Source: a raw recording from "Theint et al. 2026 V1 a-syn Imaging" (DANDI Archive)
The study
Lewy body dementias involve alpha-synuclein aggregates in cortical neurons and impaired visual perception. The authors inject primary visual cortex (V1) of Thy1-jRGECO1a mice with alpha-synuclein pre-formed fibrils, which seed aggregates, or a control solution, and image the awake mice through a cranial window over the following months.

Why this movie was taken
It is one of many recordings of spontaneous and visually evoked activity, here 1 month after injection; the file does not say which injection this mouse got. The mouse is awake and head-fixed; upper layers of V1 are imaged. jRGECO1a brightens in neurons and their processes when they fire; it does not report aggregates. Left: fluorescence. Right: rise above baseline (dF/F against each pixel's 30th percentile, 0 to +62%) in the same field; faint flickering grain is photon noise. By protocol, gratings drifting in one of 8 directions were shown to the opposite eye for 1 s, with 3 s of gray screen between; onset times and directions are unknown. The clip is a 59.6 s excerpt, raw frames 529-1128 of 1500 at 10 Hz, 4 averaged per frame (0.4 s), rigidly aligned; motion in depth remains, bleaching is uncorrected. Pixels 1.1 µm; contrast fixed; the picture may be rotated or mirrored.

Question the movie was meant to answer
Which neurons or processes change in fluorescence during grating presentation, when, and how strongly?

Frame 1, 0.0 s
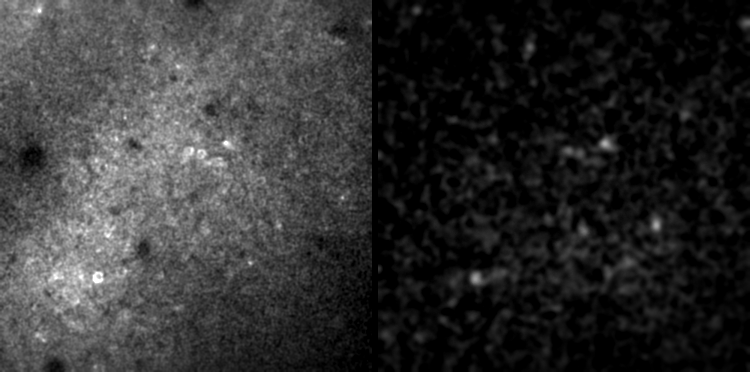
This is a sheet of upper-layer visual cortex in an awake mouse, where excitatory neurons sit in a dense felt of dendrites and axons. In Thy1 lines the sensor is carried mainly by a subset of pyramidal cells. When such a cell spikes, calcium enters through voltage-gated channels and binds jRGECO1a, which brightens within a fraction of a second and fades more slowly as calcium is pumped out. The few ring-shaped cell bodies fit a sensor kept in the cytoplasm and out of the nucleus, and the haze between them is mostly unresolved neuropil. The round dark gaps are probably blood vessels, which hold no sensor.

Drifting gratings should drive neurons tuned to each direction, so the movie tests which cells respond, and how reliably, in cortex that may or may not carry seeded alpha-synuclein.

At present activity is sparse. The brightest ring-shaped neuron is moderately above its baseline, as are a compact bright element beside the central cluster of somata and, more weakly, members of that cluster. A small spot farther off, perhaps a process, is also raised. The neuropil shows no clear shared rise. Whether this is spontaneous firing or the tail of a visual response cannot be told from one frame.

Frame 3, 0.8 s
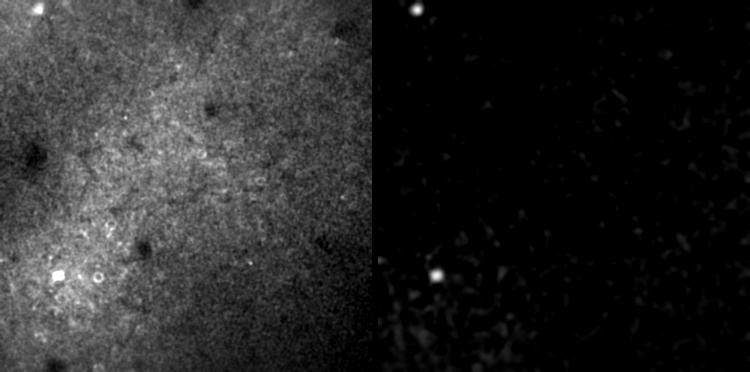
Two separate neural elements now become active while most of the field falls quiet. A soma next to the previously brightest ring-shaped neuron goes from slightly raised at 0.4 s to strongly raised now. A compact element at the far edge of the field, about the size of a soma, is already up at 0.4 s and climbs a little further. A rise over a few hundred milliseconds fits a short burst of spikes loading the cytoplasm with calcium faster than it is cleared. The ring-shaped neighbour drops to baseline as this soma rises, so the drive is cell-specific.

The central cluster and the weak grain across the neuropil also fade. The ring-shaped neighbour remains a sharp ring as it dims, so it is still in the plane, and its fall probably reflects calcium leaving the cell rather than a change of focus. The two strong rises could be tuned visual responses or spontaneous firing.

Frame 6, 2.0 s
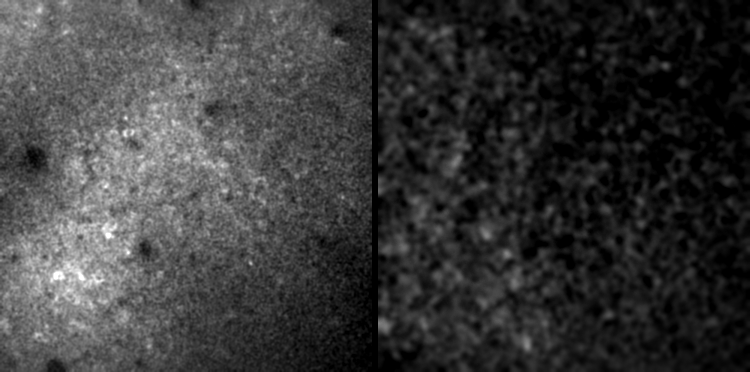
The two active elements fall silent, and a weak, shared rise then spreads through the neuropil. The strongly raised soma is near baseline by 1.2 s, again showing a dim nucleus inside a cytoplasmic ring, so it is still roughly in the plane and its firing has probably stopped. The element at the far edge fades more gradually, weak at 1.2 s and almost gone by 2.0 s. Brief bursts followed by calcium extrusion would fit: in Thy1-jRGECO1a mice somatic signals halve in about 0.11-0.18 s (PMC6181368), so a cell can return to baseline between two frames here. The slower element probably fired longer.

From 1.6 s neuropil rises slightly over most of the field, by a few percent, and by 2.0 s more on the side with the brighter somata (about 11%) than on the far side (1-3%). Only a few spots, including the central cluster, stand out, and weakly. This could be many axons and dendrites driven together by a grating or by arousal. The resting rings and vessel outlines give little sign of a depth shift at this moment.

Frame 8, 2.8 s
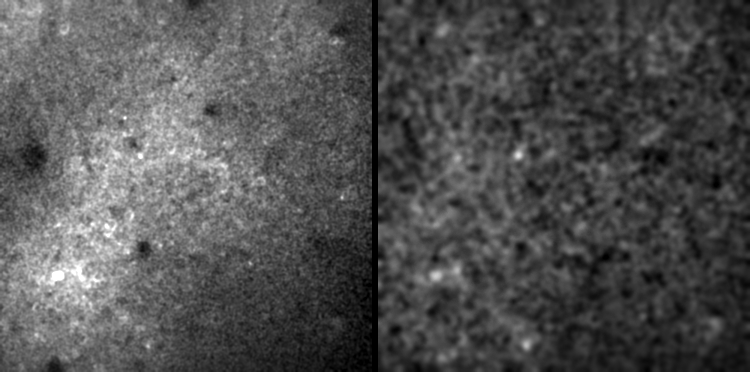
Activity goes from isolated elements to a shared rise across nearly the whole neuropil. First, a compact element near the field edge, on the bright-soma side and faintly raised at 2.0 s, flares strongly at 2.4 s and is much weaker by 2.8 s. Its small size, about 7 µm, suggests a process or the cap of a soma, perhaps loaded with calcium by a brief burst. As it fades, the soma that burst at 0.8 s is raised again and fills in, its neighbour rises less, and a small spot beside a vessel in mid-field appears.

At 2.8 s the neuropil rise, until now mainly on the bright-soma side, reaches the previously quiet far side within one frame and stands at about 15-20% everywhere. Many axons and dendrites driven together, by a grating or by arousal, could do this. The resting rings and vessel outlines match the rest of the movie here, so a depth shift is unlikely to be the main cause. Whether the rise persists will help separate these.

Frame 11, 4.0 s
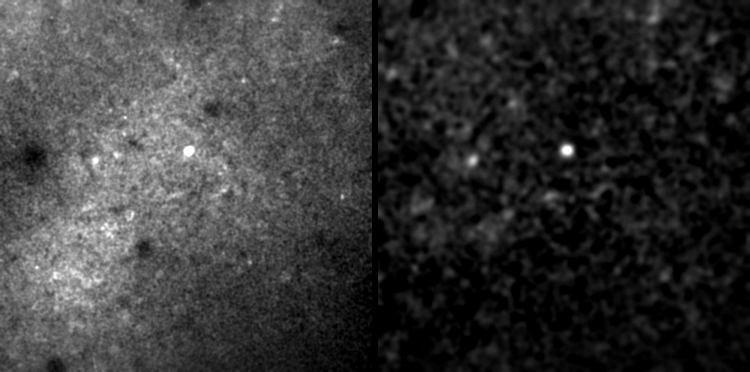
Visual cortex now passes through its most synchronous moment so far, then quiets abruptly. At 3.2 s several compact elements, about 9-11 µm across and so probably somata or their caps, brighten together: two near the large vessel at the field's side, one at the edge beyond it, and two in mid-field. Their time courses differ. One mid-field element is strongest at 3.2 s and nearly gone by 4.0 s. The other, a member of the central cluster, is still rising at 3.6 s and remains very bright at 4.0 s. One of the two by the large vessel is also still about 50% above baseline then. Both survivors probably fire later or longer than the rest.

The neuropil rise persists through 3.6 s, strongest near the large vessel, so a shared input now seems more likely than a momentary depth shift. A grating or arousal could supply it; lasting roughly a second fits a grating but does not prove one. By 4.0 s neuropil has fallen to less than half. With this sensor's half-decay of 0.11-0.18 s in Thy1 mice (PMC6181368), the fall needs no motion to explain it. Only at 3.2 s does the resting structure differ clearly from the other frames, so a brief depth shift may affect which elements show then.

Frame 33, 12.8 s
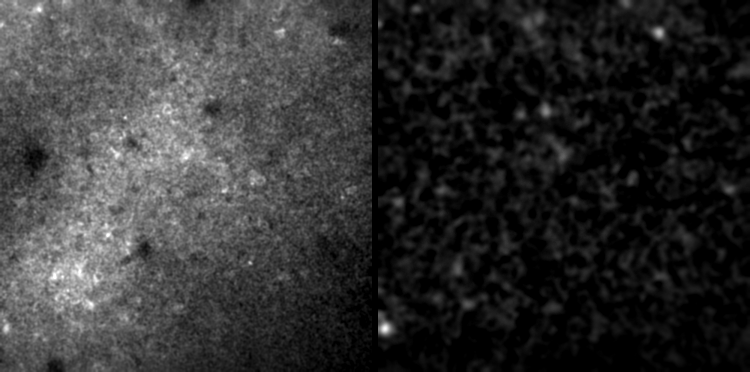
Visual cortex goes through two more shared episodes and is largely quiet again by 12.8 s. After near silence at 4.4-6.0 s, neuropil rises by about 10-12% from 6.4 to 7.6 s and falls by 8.0 s. The pair toward the large vessel joins moderately at 7.2-7.6 s, while the mid-field cluster soma stays silent. Neuropil then builds slowly from about 9 s to a field-wide high at 11.2 s, suggesting shared input to many axons and dendrites, and is back down by 12.0 s.

The mid-field soma joins this second episode: it is bright from 10.8 to 11.6 s and fades until nearly gone by 12.4 s. That fade is slower than the sensor's own decay, so its firing probably tails off. The pair toward the large vessel and a soma in the bright group also peak at about 11.2-11.6 s. Neuropil has now peaked near 3.6, 7.2 and 11.2 s, close to the 4 s stimulus cycle, which makes visual drive plausible; recruitment of the mid-field soma in only two of the three suggests selectivity. Arousal could contribute.

A corner element does the opposite, being bright at 5.2, 8.8 and 12.4 s, just after or between the rises; its firing or its focus differs. At 12.8 s two other peripheral elements are active, without a neuropil rise.

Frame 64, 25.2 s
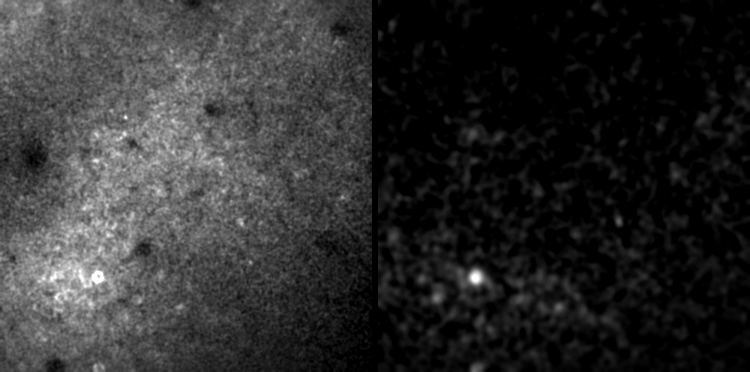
Visual cortex goes through three shared episodes, then switches to individual cells firing in turn. Neuropil is raised at 13.6-15.6 s, most strongly by about 13% at 19.2 s after building from 18 s, and again by about 9% at 22.8-23.2 s, as if many axons and dendrites received common input. Different cells join each. The mid-field soma is strong at 14.8 s while the pair toward the large vessel is weak. At 18.8-19.6 s the ring-shaped soma of the bright group fills in, and one of that pair is strong from 19.2 to 20.0 s, outlasting the neuropil. At 23.6 s, as neuropil falls, the mid-field soma and this partner peak together. The neuropil peaks stay roughly 4 s apart, which strengthens the case for visual drive with cell-specific selection, although unseen onsets and arousal leave it open.

At 24.0 s another soma in the bright group flares and is nearly at baseline by 24.8 s, when the whole field is dim. The ring-shaped soma then jumps at 25.2 s. Its ring was already in focus at baseline, so a spike burst is more likely than motion, and with neuropil only slightly raised its drive looks cell-specific.

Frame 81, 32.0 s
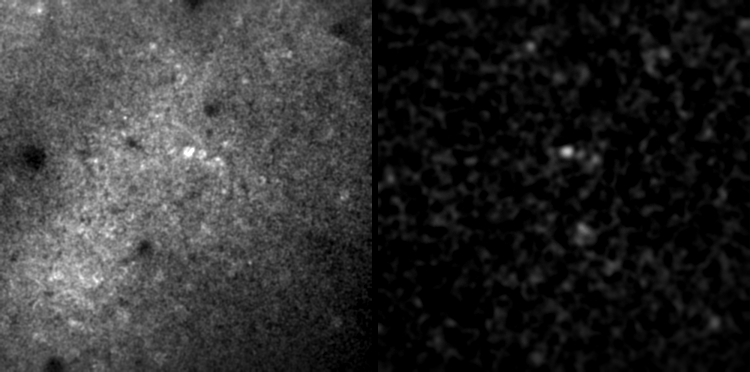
Visual cortex goes through two shared episodes, the first among the strongest so far. The ring-shaped soma that flared at 25.2 s is back at baseline by 25.6 s. Neuropil rises from 26.0 s to about 15-20% across the field at 26.8 s and has fallen by 28.0 s. Cells are recruited in sequence: elements around the central cluster peak at 26.4 s, before neuropil does, while the mid-field soma, the pair toward the large vessel and an element on the far side are strongest at 27.2-27.6 s. This order fits shared input that engages some cells early and others late.

After scattered firing until 29.6 s, neuropil begins to rise again at 30.0 s, mostly on the side away from the bright somata, spreads by 30.4 s and is strongest at 31.2-31.6 s. A far mid-field element, one of the pair toward the large vessel and one member of the central cluster brighten then. By 32.0 s neuropil has quieted, and the mid-field soma, this member's neighbour, is strongest only now, which suggests late firing. The two neuropil peaks lie about 4.4 s apart, again close to one stimulus cycle and favouring a visual response, though arousal remains possible.

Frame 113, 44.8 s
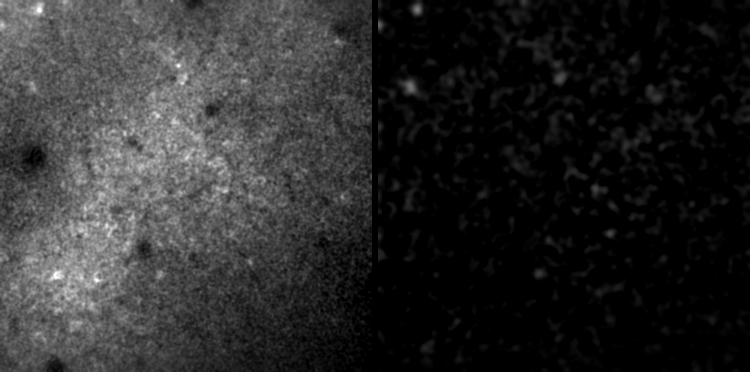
Visual cortex goes through three more shared episodes, each with a different mix of active cells. Neuropil peaks at 34.8 s by about 9-16%, at 39.2-39.6 s by up to about 15%, and at 42.8-43.6 s by about 9%, with near silence between. The first recruits cells most strongly: one of the pair toward the large vessel is bright from 35.2 to 36.4 s, outlasting the neuropil, together with the mid-field soma and two somata of the bright group. The second, despite its strong neuropil, brings that vessel-side cell up only moderately and the mid-field soma not at all. Peaks about 4 s apart with changing cells fit gratings of different directions, without excluding arousal.

The third rise begins at 42.4 s, first away from the bright somata. A central-cluster cell flares at 42.8 s and is weak by 43.2 s; the mid-field soma then peaks with both vessel-side cells at 43.6 s, just before the field quiets.

The corner element is bright at 38.4, 40.8 and 44.4 s and low during the rises. This repeated opposition could be an offset response or suppression, though depth motion is not excluded. A soma near the bright group lights up at 44.4 s and is gone within 0.4 s, fast but possible for this sensor after a short burst.

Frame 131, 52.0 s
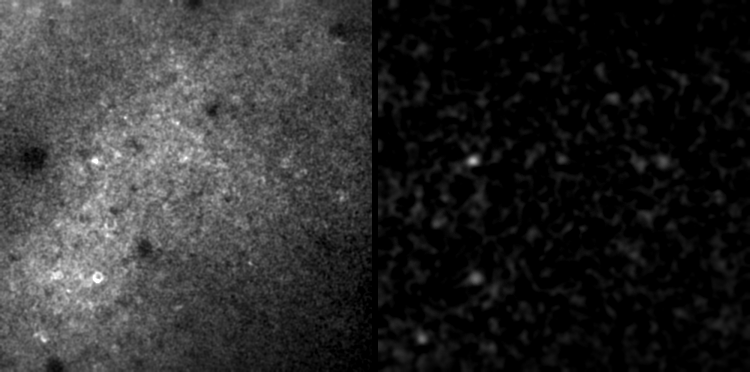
Visual cortex goes through one ordinary shared episode and then a longer one in two phases. Neuropil is raised by about 11% at 46.4-46.8 s and still partly at 47.6 s; a cell near the central cluster is active from 45.6 s, and the ring-shaped soma of the bright group flares briefly at 46.8 s. After silence at 48.0-48.8 s, neuropil rises field-wide at 49.6-50.0 s, weakens at 50.4-50.8 s, rises again at 51.2-51.6 s and is at baseline by 52.0 s.

The ring-shaped soma joins both phases: it fills in at 49.6-50.0 s, is barely raised at 50.4 s, recovers by 51.2 s and is a ring again at 52.0 s. Two bursts can explain this, because the sensor's half-decay in Thy1 mice is 0.11-0.18 s (PMC6181368) and the resting structure gives no clear sign of refocusing. Toward the large vessel, one pair is active only at 49.6 s, and different neighbouring cells at 51.2-51.6 s, one of them outlasting the neuropil.

The second phase falls about 8 s after the 43.6 s peaks, as gratings every 4 s would predict. The first comes too early for that series, so spontaneous drive, arousal or movement is likelier there. The corner element is bright at 48.4 s but also at 46.0-46.4 s, as neuropil rises, so its opposition is not strict.

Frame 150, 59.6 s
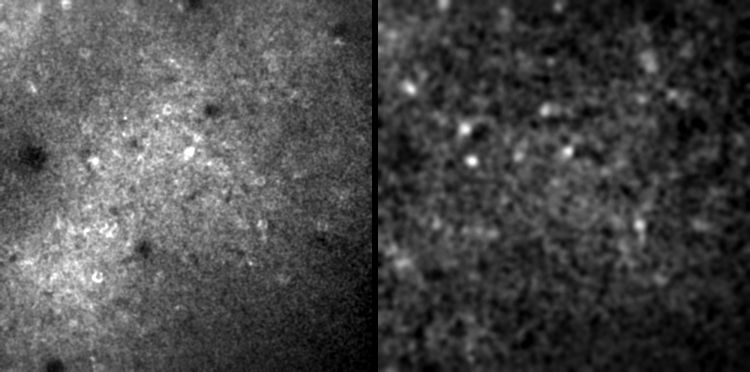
Visual cortex passes through a weak shared episode and isolated firing into a strong shared episode, and the clip ends during it. Neuropil rises by only 5-8% around 54.8 s, with one vessel-side cell weakly raised. A soma at the field edge is already strong at 54.4 s, and another edge element follows at 55.2 s. The soma in the bright group that burst at 0.8 s then flares at 56.0 s in nearly silent neuropil and is quiet by 56.4 s; another element on that side follows at 57.2 s. Such isolated rises suggest cell-specific firing.

Neuropil builds from 57.6 s to a field-wide high at 58.4 s as the ring-shaped soma fills in. It weakens at 58.8-59.2 s and rises again at 59.6 s, when the pair toward the large vessel, the mid-field soma and other scattered elements are strongly raised. The ring-shaped soma is then a sharp ring near baseline, so it is still in the plane and has probably stopped firing.

The peak at 59.6 s falls two 4 s cycles after that near 51.6 s and again brings up the vessel-side pair, so a grating response is plausible, perhaps with arousal or spontaneous drive contributing to the earlier phase at 58.4 s. Without onset times neither is proven.

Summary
Upper-layer visual cortex alternated between near silence, with isolated cells firing, and brief rises shared across the neuropil. jRGECO1a reports the calcium that enters when neurons fire. A field-wide rise therefore probably reflects many axons and dendrites driven together, while a filled-in soma suggests a spike burst in one cell. The field was quiet at 0.0, 12.8 and 44.8 s and broadly raised at 2.8 and 59.6 s.

Neuropil rose in nearly every 4 s cycle, by about 10% on average, with an extra rise near 50 s. Other mice viewing gratings show the same 4 s rhythm; two black-screen recordings of this mouse, made months later, do not. Because the rise scales with resting fluorescence, stray screen light is an unlikely main cause. Grating drive is therefore the leading explanation. Different somata joined different episodes, and some fired in nearly quiet neuropil (25.2, 56.0 s). Falls within 0.4 s are compatible with this sensor, whose half-decay in Thy1 mice is 0.11-0.18 s (PMC6181368). Clear evidence of an altered image plane was found only at 3.2 s, although small depth shifts cannot be excluded.

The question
Partly answered. Of the 120 most active sites, 46 followed the 4 s cycle, against about one expected by chance. The clearest are the pair toward the large vessel, the mid-field soma of the central cluster, and the neuropil. One vessel-side cell rises about 40-60% above the surrounding neuropil near 3.6, 11.2, 19.2, 27.6, 35.6, 43.6, 51.6 and 59.6 s, and less (about 13-37%) in the cycles between. The mid-field soma is strong near 4.0, 11.6, 14.8, 23.6, 27.2, 32.0, 35.2, 43.6 and 59.6 s and nearly silent in some other cycles. Neuropil rises are weaker, mostly 8-16%, and last about 1-2 s. Without onset times or directions, the movie cannot prove visual responses in single cells, give latency or tuning, or say anything about aggregates.

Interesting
1. One cell toward the large vessel responds more strongly on alternate cycles, about 8 s apart, in all 15 cycles; its partner largely follows. This could reflect orientation tuning if directions were stepped in order, or adaptation. The population as a whole does not alternate, and the pattern was picked out afterwards. Whether the peaks also grow every 16 s cannot be judged, because they reach the display limit. The stimulus log and randomized trials would test it.

2. The corner element is usually bright just after or between neuropil rises (5.2, 8.8, 12.4, 16.4, 40.8, 44.4, 48.4 s), and its locking to the 4 s cycle is beyond chance. That favours an offset response or suppression by gratings over random depth motion, but it is also bright during the rise at 46.4 s, and stimulus-locked movement is not excluded. Volumetric imaging or a calcium-insensitive second fluorophore would decide.

3. Cells are recruited in sequence: some near the central cluster peak early in the rise (26.4 s), while the vessel-side pair and the mid-field soma peak about a second later (27.2-27.6 s), often as neuropil falls. Shared input reaching cells with different response timing could explain this. I am only moderately sure, since arousal or movement locked to the stimulus could add to field-wide changes. Tracking pupil and running, and imaging axons and somata with separate sensors, would test it.

